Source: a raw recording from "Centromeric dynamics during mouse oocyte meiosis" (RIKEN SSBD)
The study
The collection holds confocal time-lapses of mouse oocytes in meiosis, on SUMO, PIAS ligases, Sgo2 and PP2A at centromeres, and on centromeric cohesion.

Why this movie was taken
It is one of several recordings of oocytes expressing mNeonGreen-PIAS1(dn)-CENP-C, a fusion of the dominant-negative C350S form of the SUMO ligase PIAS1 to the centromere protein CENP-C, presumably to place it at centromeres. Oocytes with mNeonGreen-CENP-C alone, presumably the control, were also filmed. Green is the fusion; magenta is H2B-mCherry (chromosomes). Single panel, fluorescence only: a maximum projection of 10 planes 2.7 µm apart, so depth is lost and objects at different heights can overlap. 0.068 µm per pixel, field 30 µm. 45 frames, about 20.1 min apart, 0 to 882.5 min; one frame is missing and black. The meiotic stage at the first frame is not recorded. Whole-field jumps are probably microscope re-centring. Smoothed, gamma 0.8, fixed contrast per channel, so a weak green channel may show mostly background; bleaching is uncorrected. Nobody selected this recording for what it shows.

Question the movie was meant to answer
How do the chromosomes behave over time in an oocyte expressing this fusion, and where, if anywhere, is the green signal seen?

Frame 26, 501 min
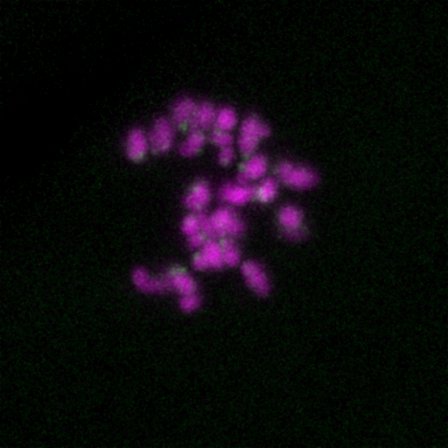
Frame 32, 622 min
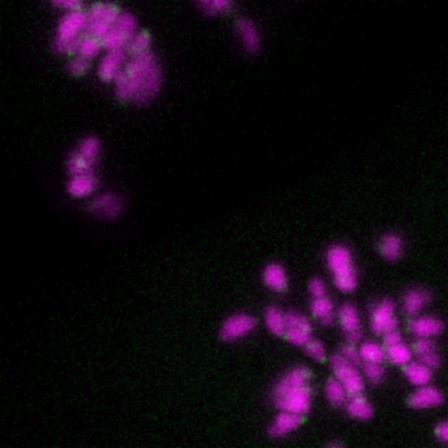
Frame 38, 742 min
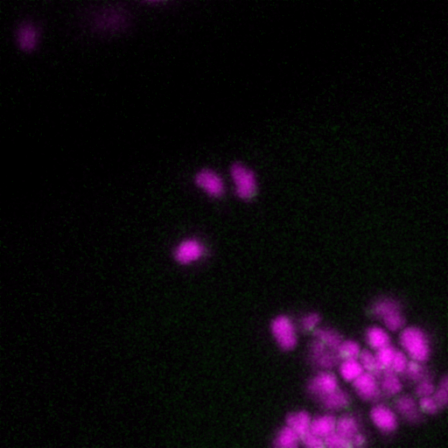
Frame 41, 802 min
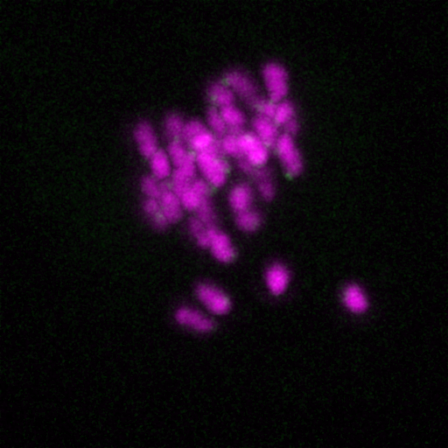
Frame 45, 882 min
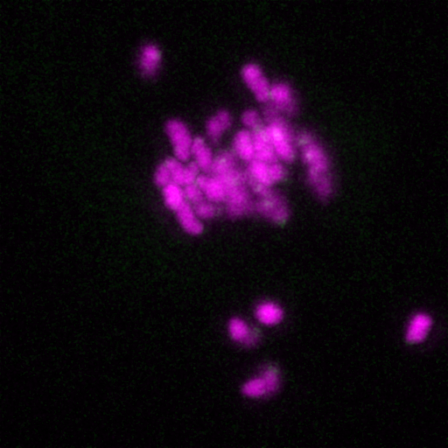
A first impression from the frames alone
Unaligned bodies form a rosette around an empty spot well off the plate, with centromere foci turned inward. Frames: at 842 min about six separate bodies surround a chromatin-free area roughly 9-10 µm from the plate centre. Several carry a weak mNeonGreen focus on the side facing that area, not the plate. Four bodies surround a similar space at 882 min. Four or five bodies already lay on this side at 802-822 min, while fewer lie on the opposite side. Knowledge: lone chromatids or mono-oriented pairs can attach to one pole, with arms pushed outward. Inference: the empty area marks a focused spindle pole that collects stragglers. If the imbalance between sides is real, the poles may differ in how they hold unpaired chromatids, perhaps because one is nearer the cortex. With so few bodies, chance could also produce it.

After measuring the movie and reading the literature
Stray egg chromosomes point centromeres at presumed pole
In two of four mouse oocytes carrying a disabled SUMO ligase fused to a centromere protein, chromosome bodies away from the main plate mostly turned their centromeres toward a spot about 10 µm to its side, where a spindle pole might lie, though no pole was imaged.

No pole or microtubule was imaged, so that the empty area is a spindle pole remains inference, and the orientation behind it is clear in 2 of 4 PIAS1(dn)-CENP-C oocytes, not all.

At 842 min six chromosome bodies lie on one side of a rough metaphase II plate around an empty area. Three elongated ones carry a sharp centromere focus at the inner tip; of the others two are weak and one is nearly end-on. The five usable vectors converge 12.6 µm out and 6 µm off the plate normal (p = 0.008). This is one frame of four testable singly; the others give p = 0.055, 0.15 and 0.30. The next frame, omitted from the original sheet, has three bodies on that side and no ring. I saw no such ring in sampled frames of three sibling movies.

What persists is the orientation. Over the last six frames 21 of 22 foci lie within 90 degrees of the direction to a site 10 µm from the plate on the same side, and removing frame 43 does not weaken the fit. Bodies nearer than 10 µm have outward centromeres; those beyond face back on average, weakly here. L14 gives the same broad optimum (34/40 foci). L27 fails (6/11, p = 0.15), and L12, with six foci, fits the plate centre about as well and has the wrong outward sign. Bodies recur between frames, so pooled p values are optimistic.

The data are a maximum projection of planes 2.7 µm apart. Projection could have made the ring outline and displaced individual foci. It gives no obvious reason for a position-dependent orientation in two oocytes, but no 3D test was possible. Smoothing and fixed contrast could affect weak broad foci, not the strong tips. Excerpting hid the frame without a ring.

The simplest biology is kinetochore attachment to one pole, arms away. An extra aster remains possible. Whether strays are single chromatids, and whether the fusion caused them, was not tested; one control egg lacks distant strays in three usable frames.

The proposed stronger pole is not supported: the fuller side changes from 5:1 to 0:4 between frames 40 and 41, with a spindle half-turn not excluded. L14's equal totals (22:22) are weak evidence, since sides were named by image direction.

The likely source paper was not readable; a citation says PIAS/SUMO maintains cohesion after anaphase I. The nearest opened paper, PMC9858517, describes scattering and side changes of single chromatids after Rec8 loss in mouse eggs. Only the 2D centromere-direction measurement is added, and it is what known attachment would predict.

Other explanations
1. Chance arrangement in projection: the six-body ring shape, clear in one frame of this movie, is probably partly this (about 60% for the ring). For pooled orientation about 8%; simple chance fits poorly (p at or below 0.0008) but repeated bodies weaken that.
2. Strays moving to the plate with centromere leading: plate-centre model 0.19 here and 0.16 in L14 against 0.66 for the pole model. It fits L12 as well or better (0.52). About 10% as main account here.
3. Centromeres simply facing away from the plate: explains bodies inside 10 µm, not the mean reversal beyond, though that is weak here (-0.15). About 8%.
4. Green artefact or bleed-through: tip foci are 19-26 SD and at or beyond the red edge. About 2% for them; possible for the weak broad foci.
5. Small extra spindle or aster: not excludable without microtubules, and the frame 43 point is 6 µm off-axis. About 12%.
6. Fixed pole asymmetry: about 7%. The full side swaps between frames 40 and 41. L14's 22:22 sum is only weak evidence because sides were defined by image direction and bodies recur.

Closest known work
Nearest: PMC9858517 (passages opened): mouse eggs with partial Rec8 removal; single chromatids scatter under microtubule pulling and are often repositioned to opposite sides of the equator. Same: scattering and side changes. Differs: other perturbation, 3D tracking. Left as new: only a 2D measurement of centromere direction to a presumed pole in two PIAS1(dn)-CENP-C oocytes, not found in the passages read and expected from monopolar attachment.
PMC8629431 (passages opened): univalents move back and forth between poles in mouse oocytes. Same: travel between poles; differs: meiosis I univalents.
PMC12618256 (passages opened): REC8 degradation scatters single chromatids in eggs; no centromere direction in passages read.
PMC3149067 (passages opened): single chromatids leave the plate in arrested human cells, attributed to kinetochore pulling; mitosis.
PMC12436617 (passages opened): single chromatids with unrestrained separase; cites the likely source.
PMC8013787 (passages opened): meiosis II cohesin deprotection; no ring in passages read.
PMC12540731 and PMC12540835 (not opened): congression of polar chromosomes in mitosis.

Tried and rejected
A first pooled script gave no output and was replaced by a faster one. Plate-centre attraction rejected as the main model here and in L14, not in L12. Stable pole imbalance rejected for lack of support. L27 transmitted light viewed: a clear zone is visible but is not a pole marker. L10 rejected as a meiosis II control. Bodies were not linked between frames. Not run: frame-block test, test of the outward component against zero, and robustness to segmentation and focus thresholds.

